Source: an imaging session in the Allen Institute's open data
# Motor cortex following a spout it barely controlled

For 26 minutes, one neuron in a mouse's motor cortex was meant to pull a water spout towards the animal's mouth. The mouse won its first 109 trials in a row, then lost 16 of its last 20. It looks like an expert getting tired. In fact the neuron's signal was so faint that random flicker did most of the pulling, and the wins ran out because its fluorescence faded.

This accident shows what one patch of upper motor cortex did when water arrived largely regardless of its activity. It was far from idle. The whole patch brightened as each trial began, appeared to register single steps of the spout, and fell quiet once the spout had arrived. Then, about six minutes in and with every trial still being won, it lost most of its immediate response to the start of the trial.

## The circuit and the task

Layer 2/3 of motor cortex combines input from sensory cortex, thalamus and other frontal areas, and excites the deeper neurons that send commands out of the cortex. A brain–computer interface bypasses that output. One "conditioned" cell is tied directly to reward, and the circuit has to discover which cell it is.

Each trial began with the spout withdrawing, followed 0.18 s later by a tone. Whenever the conditioned cell's fluorescence exceeded a fixed threshold, the spout could step forward by 0.68 mm, and the brighter the cell, the faster the steps came. Nine steps within 10 s brought it to the reward position, where a lick released water. After a reward, the next trial waited until the cell had stayed below threshold for half a second. The mouse completed 152 trials and won 128.

In published work on this task, using the green calcium indicator GCaMP6s, the conditioned cell roughly doubles its activity within 40 trials while most other cells change little. It delivers the spout in brief bursts, mostly in the last second before reward (Daie et al., 2026, preprint).

This mouse, a female aged four and a half months, instead carried the red indicator jRGECO1a, expressed mainly in excitatory pyramidal neurons (Dana et al., 2018). Nineteen presumed cell bodies chosen by the experimenter were recorded about 19 times a second, 125 µm deep in primary motor cortex, near the top of layer 2/3. I call the 18 unconditioned cells the neighbours. The mouse was also prepared for labelling the noradrenaline neurons of the locus coeruleus, but no trace is identified as coming from their axons. Its previous training is not recorded.

Activity is given as a percentage of resting fluorescence. Each cell's signal includes some light from the neuropil, the surrounding mesh of axons and dendrites.

## 1. The conditioned cell had little control and showed no learning

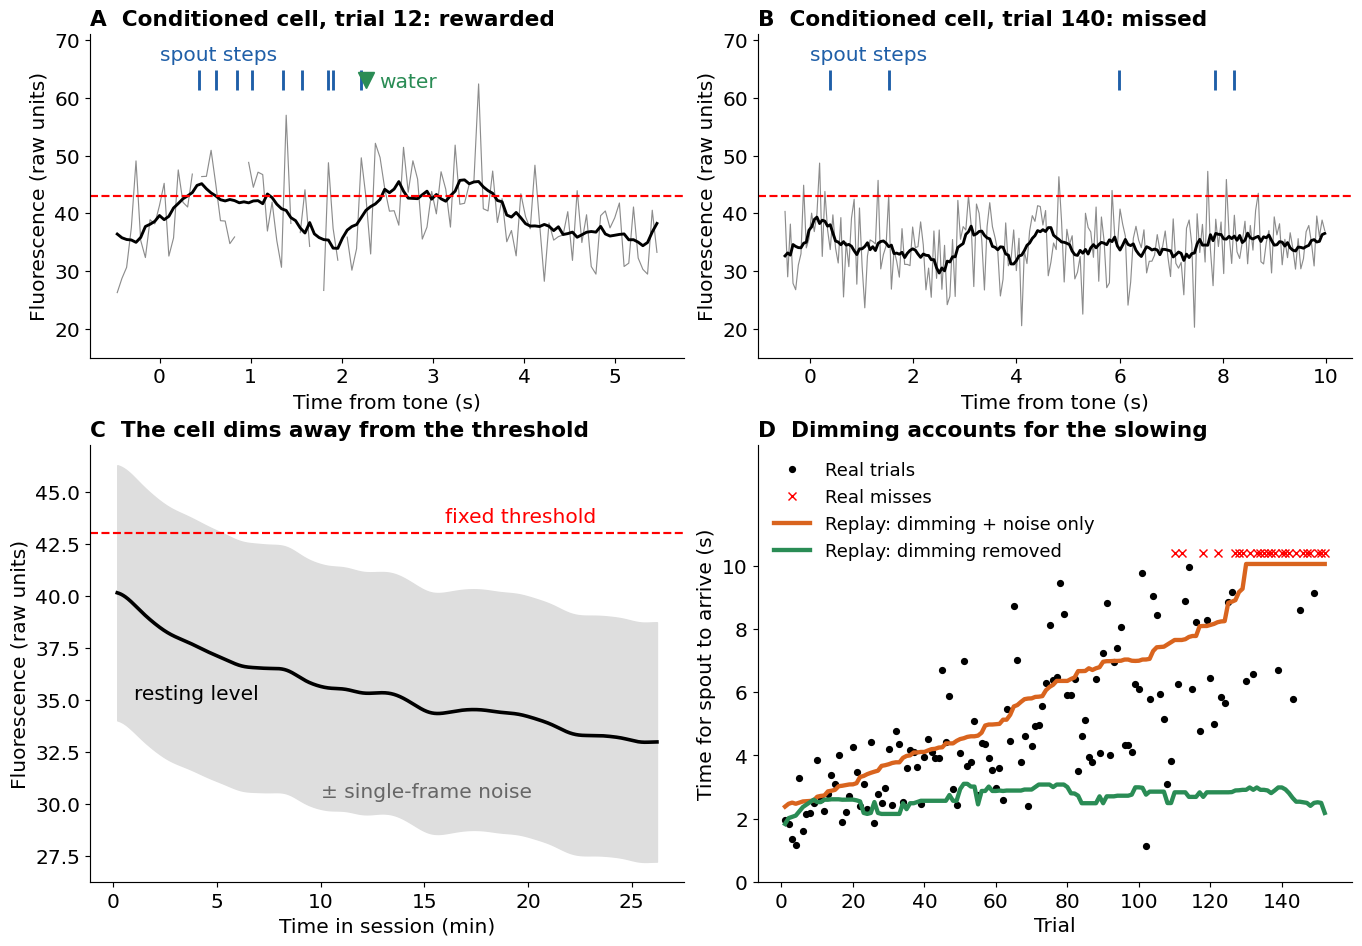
Panels A and B show the conditioned cell in an early and a late trial, with single frames in grey and a half-second average in black. The spout steps followed this cell's threshold crossings by about 0.1 to 0.35 s, and no other cell led them in that way. But 80% of the crossings lasted a single frame, too brief for a calcium transient. Frame-to-frame noise amounted to 16.5% of resting brightness and the slower, plausibly biological signal to only 5.6%. Nine-tenths of the variance reaching the controller was therefore noise.

The controller's rule is simple enough to replay. Given the real trace, it reproduces the spout's arrival times closely (correlation 0.94, median error 0.24 s) and yields 134 wins against the actual 128, with most of the excess in the last 20 trials. Given only the cell's slowly changing average brightness plus random noise, it still yields 130 wins. Given the real trace with the flicker averaged away, at the same threshold, it yields nine.

Activity timed to the trial did help a little at first. In trials 2–42, it brought the spout in 0.3 s sooner than activity borrowed from nearby moments did (2.9 against 3.2 s, p ≈ 0.01). That advantage came from a brightening the cell shared with its neighbours, and vanished when the shared part was taken out. None was detectable in later trials, or over the session as a whole.

Nor did the cell become more active. During trials it averaged 6.0% above rest in the first 20 and 3.2% in the last quarter of the session. Its activity in the second before reward showed no trend. Most neighbours declined more, but they had started higher.

The likely cause of the noise is a shortage of light. The automatically generated session records give an excitation wavelength of 920 nm, which, if correct, is far from the 1,100 nm at which this mouse line was characterised in cortex (Dana et al., 2018). Reinforcement needs reward to depend on what a cell does, and here that dependence was weak. The session says little about whether this cell could have learned with a cleaner signal.

## 2. Fading fluorescence explains the late failures

The spout took a median of 2.4 s to arrive in the first 20 trials and about 6 s around trial 100. The first miss came on trial 110, after nearly 18 minutes, and 24 of the last 43 trials were lost.

Between the first and last four minutes of the session, all 19 cells dimmed, by 10.5 to 18.6%. The conditioned cell lost 15% while its threshold stayed fixed (panel C). Its resting level went from 0.7 noise standard deviations below threshold to 1.7 below, and the share of frames above threshold dropped from 32% to 7%. With the dimming removed, the same activity wins essentially every replayed trial, and the last 20 take under 3 s on median (panel D). Dimming and noise alone reproduce the slowing.

The mouse still wanted the water. It collected every reward on offer, licking a median of 0.10 s after the spout arrived early in the session and 0.12 s late. It made about ten licks in the next two seconds throughout. One measure did slip: licks ahead of arrival occurred on 95% of early wins and 74% of late ones.

Bleaching of the indicator is the probable mechanism. Drifting focus fits less well, because every cell dimmed, and brightness did not recover on two occasions when the focal plane moved back towards its starting depth.

## 3. The whole field rose at the start of a trial

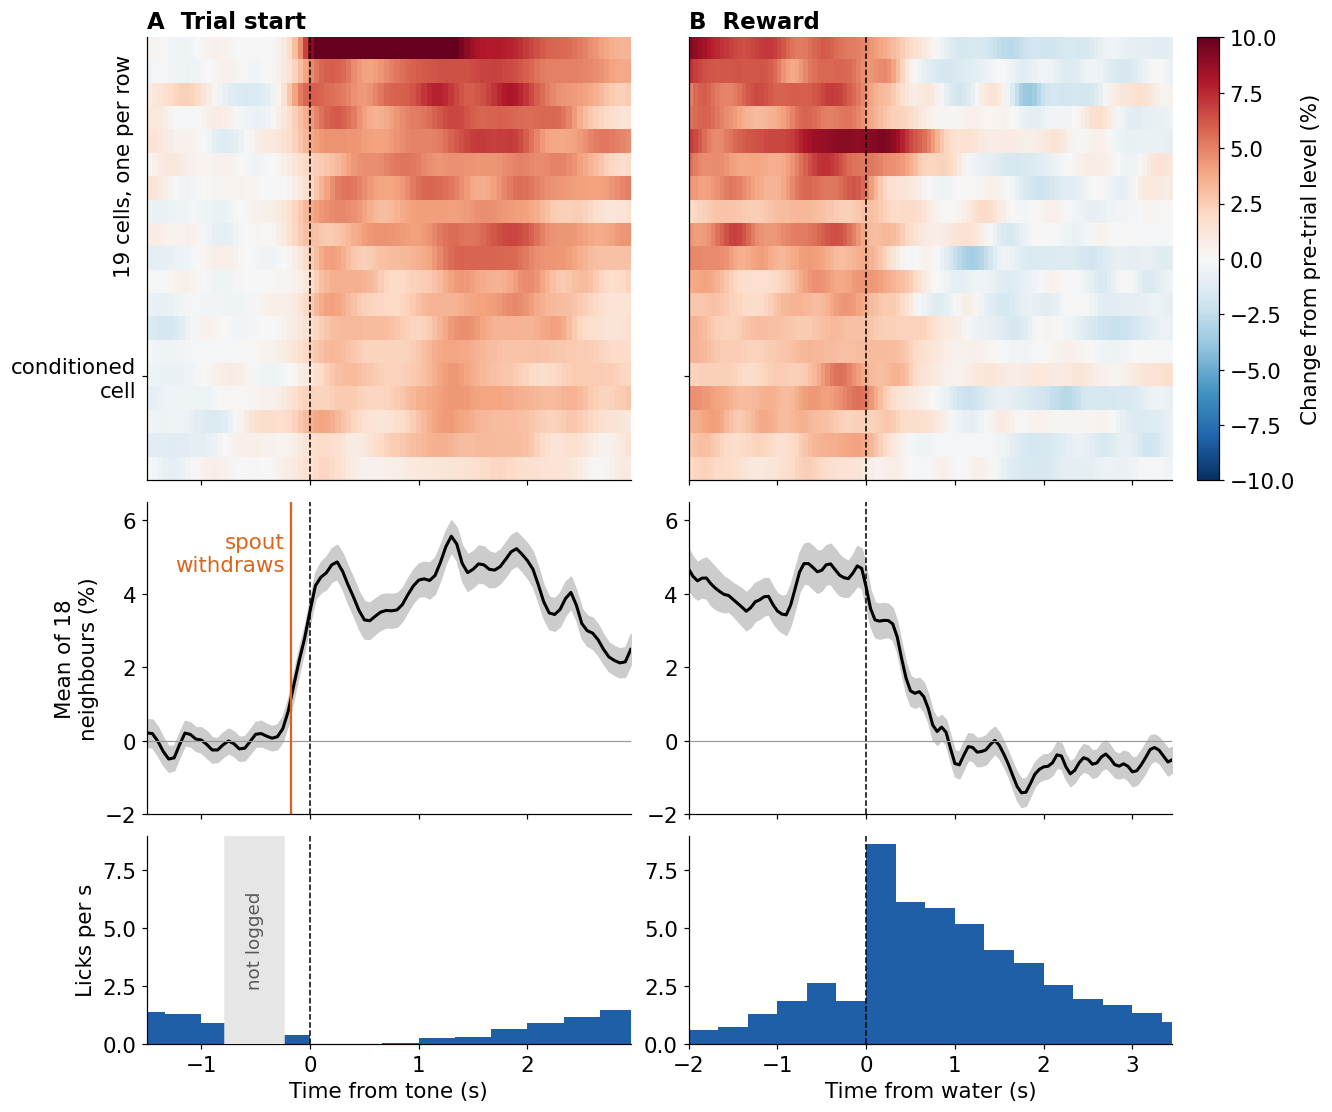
Faint as they were, the cells followed the task clearly when averaged over trials (shading around the averages is one standard error). Eighteen of the 19 brightened in the first second after the tone, each beyond what randomly shifted timing produces (p < 0.01). The neighbours rose by 4.0% on average and the conditioned cell by 2.7%. None was suppressed.

The rise began roughly 0.15 s before the tone, as the spout withdrew. Timing is uncertain by up to about a tenth of a second, but the withdrawal is the likelier first trigger. The rise did not need a preceding reward: late in the session it measured 2.7% after misses and 2.0% after wins, with no reliable difference.

These are not 18 independent discoveries of the same event. In the median cell, 69% of the variation that was not noise was shared with the rest of the field. In mouse visual cortex, neuropil signals are known to be more reliable than those of cell bodies and highly coherent over at least 200 µm (Lee et al., 2017). The shared signal here is probably in large part such a sum over many axons and dendrites. It indicates that the local tissue was activated, without proving that each cell fired.

Brain motion is an incomplete explanation. Sideways displacement mostly stayed within about a micrometre, all cells changed in the same direction, and a 3.2% rise remained after allowing for measured motion. Motion was sampled only once a second, however, so fast jolts could have been missed. No two traces shared their frame-to-frame noise, so none appears to be the same cell counted twice.

## 4. The field fell back when the approach ended

All 19 cells dimmed between the second before reward and the period 1–3 s after it (panel B above). The neighbours fell by 5.0 percentage points, back to about their pre-trial level, and did so on more than nine rewards in ten. The fall was half complete in 0.45 s, while the mouse was licking about six times a second. No cell showed a sustained increase during drinking.

The fall was tied to the end of the approach, and was not simply the start response wearing off. At the same elapsed time in trials where the spout was still travelling, the signal slipped by a point at most. Allowing for brain motion reduced the fall to about 3 points. Licking itself did not suppress the field, which was somewhat brighter during licks before reward (6.4% above rest) than without them (4.6%). It also rose briefly, by 1.8 ± 0.5 points, when the mouse started licking again between trials.

Much of the fall may need no reward signal at all, because the spout also stops moving at that moment. When the spout happened to pause in mid-trial, the field declined in much the same way. Between one and two seconds into a pause it stood within about a point of its level after water (208 pauses), although pauses are themselves likelier when the field is dim. Only in the 62 pauses that outlasted two seconds did it clearly climb again, to about 2 points above that level. After water it stayed low.

This patch of cortex was therefore more active during the approach than during drinking, and the approach was punctuated by surges. The neighbours stood more than 10 points above their usual pre-trial level for 9% of the approach time, against 2.5% of the remaining time. My guess is that the surges accompany bouts of body movement, which subside once water arrives. No record of limb or whisker movement was available to test this.

## 5. Single steps of the spout appear to feed back into cortex

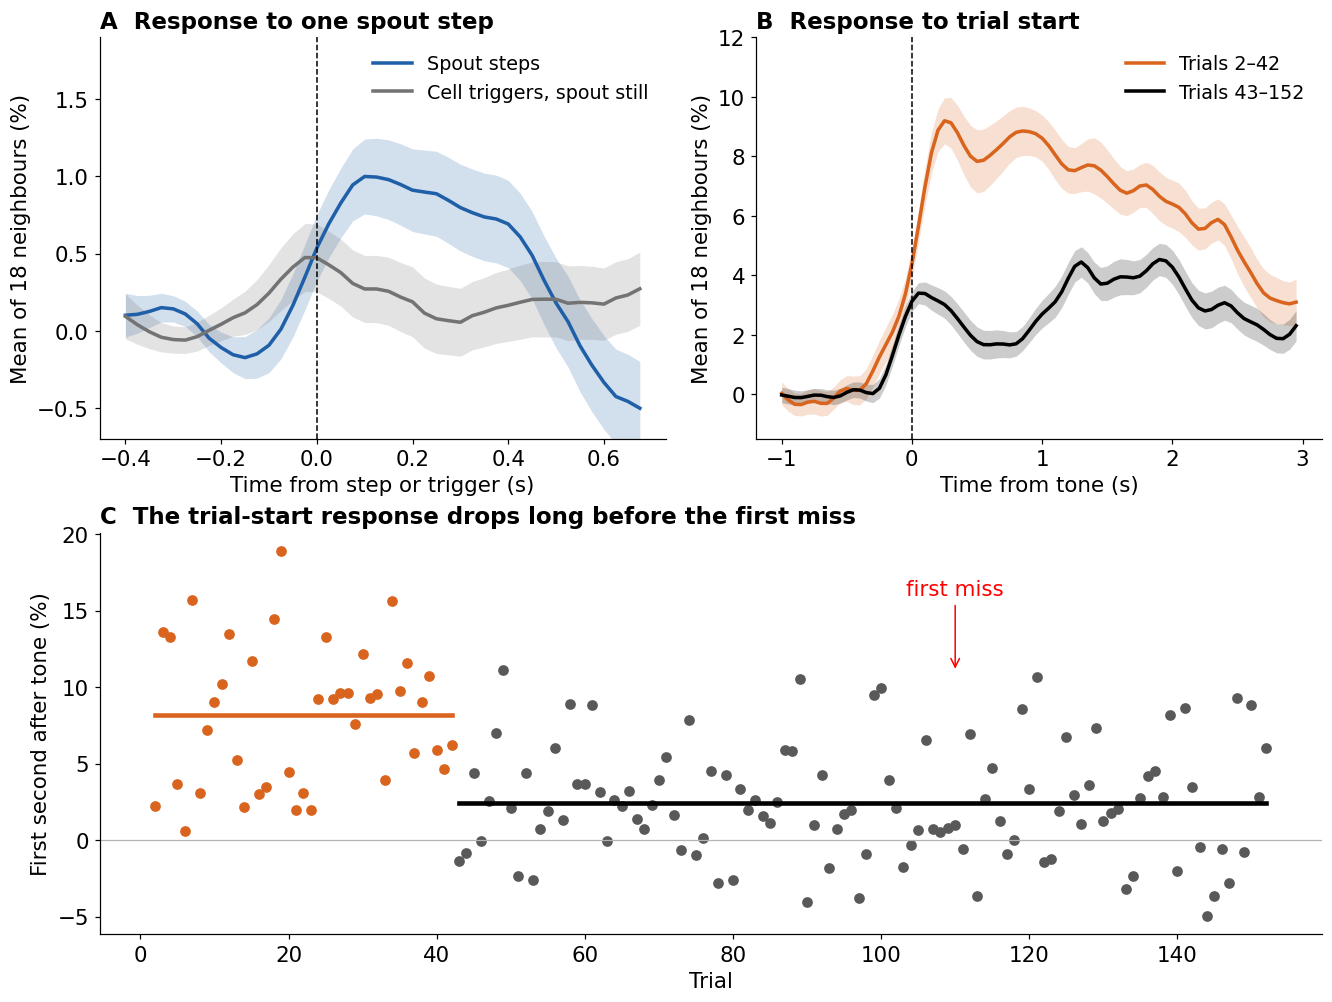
When an interface works well, it is hard to tell activity that causes a movement from activity that responds to it. Here noise set much of the timing, so the steps come closer to randomly delivered stimuli.

When a step followed a gap of about half a second or more, the neighbours brightened by 0.9 ± 0.2% (487 steps; panel A). The response peaked at about 0.1 s and was gone by about half a second. It was the same size when no lick was near (0.8%), and it was still present late in the session.

A brighter field also lifts the conditioned cell towards threshold and so brings on steps, but that alone would produce a rise of only about 0.2%. The cell also crossed threshold outside the response period, when the spout stayed still. Those events were followed by only 0.3 ± 0.2%. The difference from real steps is modest (p = 0.03), and the mouse was then in a different phase of the task, but both comparisons point the same way.

Step times were also the best single predictor of the shared signal, accounting for about a quarter of its variance against 30% for all measured variables together. Part of that link runs from field to spout, and little of it is unique to steps. Brain motion alone accounted for 18%, and motion, licks and trial events together did about as well as steps.

In the published version of the task, a pole on the spout lets the mouse follow its position with the whiskers (Daie et al., 2026). Touch, motor noise or a small reactive movement could each produce this response. Unless the steps simply jolted the tissue, news of the spout's progress reached the circuit. What it lacked was a dependable link between its own activity and that progress.

## 6. The trial-start response collapsed while every trial was still won

The most surprising change came early (panels B and C above). Through trial 42, the neighbours rose by 8.2% in the first second of a trial. From trial 43 onwards they rose by 2.4%. All 19 cells responded less. The change is best placed between trials 38 and 50, about six and a half minutes into the session and eleven minutes before the first miss.

It resembled a switch more than a slow decay. The 15 trials before it averaged 8.8% and the 15 after it 2.3%. A single step down accounts for 30% of the trial-to-trial variance, compared with 23% for an exponential decline and 19% for a straight line. A smooth exponential decline with the same scatter would favour a step this strongly less than 1% of the time.

Bleaching is far too gradual to explain this, and other responses were largely spared. The fall at reward went only from 6.1 to 4.5 points. The response to single steps persisted, as did the first 2% or so of the rise, ahead of the tone. The slowing spout accounts for less than one of the nearly six points lost, and arrival times hardly changed across the switch (3.9 against 4.1 s). Longer intervals since the last reward did not restore the response.

The large surges did not disappear, but they stopped following promptly on the tone. One began by the end of the first second on 51% of trials before the switch and 15% after it. They still came on over half of the later, longer trials, but the first began a median of 1.7 s after the tone instead of 0.4 s. This later wave, visible in panel B, faded far more gradually.

The circuit thus kept a small, fast reaction to the trial's opening, while the large response that had followed it became later and less dependable. Mice are known to move between states of engagement that last minutes and track arousal and uninstructed movement (Hulsey et al., 2024). Noradrenergic and cholinergic axons broadcast such state signals across the cortex (Collins et al., 2023).

One guess is that the mouse initially made some effort at each tone, perhaps a movement that had paid off before, and stopped hurrying because it bought only about 0.3 s a trial. Habituation or easing thirst could also produce the change, and this recording cannot decide among them.

## 7. One cell marked the start of the trial, and another may have marked arrival

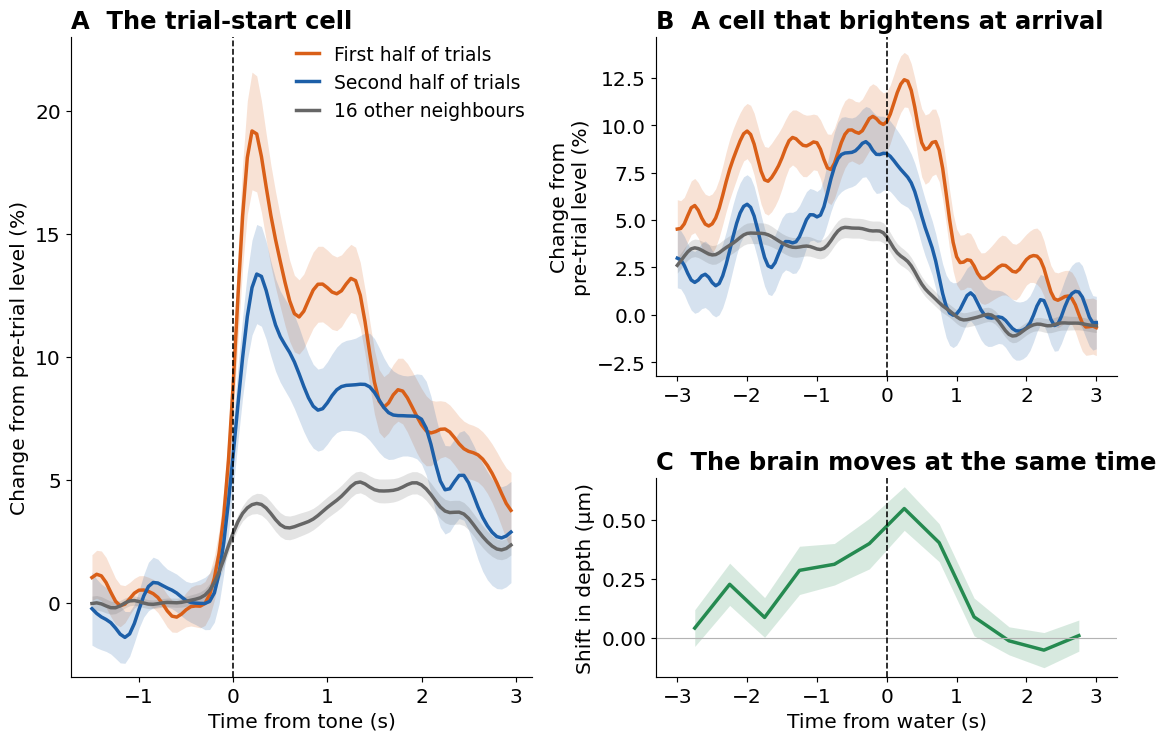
Two cells stood out clearly from the shared background. A few more departed from the common pattern only marginally.

One cell marked the start of the trial (panel A). It rose by 13.8% in the first 0.6 s, four times as much as the 16 ordinary neighbours, and peaked about 0.2 s after the tone. It also had the largest transients in the field. The part of its response not explained by the shared signal was 8.3 points in the first half of the trials and 7.5 in the second, and brain motion explained almost none of it. Across the switch at trial 43 it kept over half of its total response, while the other neighbours kept about a quarter.

The other cell brightened at arrival (panel B). Around the moment of reward it stood 8.4% above its pre-trial level, against 3.5% for the ordinary neighbours. Its own signal was near zero for most of the spout's journey, appeared after the seventh step and grew after the eighth. It was gone 1–2 s after water, although the mouse was still licking. This pattern also lasted, at 2.9 points in the first half and 3.9 in the second.

But the brain shifted in depth by about half a micrometre with the same time course (panel C), and this cell was the most sensitive of the 19 to depth, changing by about 2% per micrometre. Measured motion accounts for a quarter to two-fifths of its own signal. The remaining 2 to 3 points could reflect the nearness of the spout, the expectation of water or the preparation of the first licks, or else motion too fast to have been measured.

Smaller differences among cells were moderately stable too. The sizes of their trial-start responses correlated at 0.85 between session halves, or 0.52 without the strongest cell, and their falls at reward at 0.59. Some of that stability may reflect a fixed share of neuropil in each signal.

A plausible reading is that the trial-start cell receives a specific input that keeps reporting the trial's opening, on top of a diffuse drive that depends on the animal's state. In this one mouse, the diffuse drive in the first second of a trial lost about 70% of its strength within a few minutes. That cell went on marking the spout's departure, even as the signal that brought it back faded.

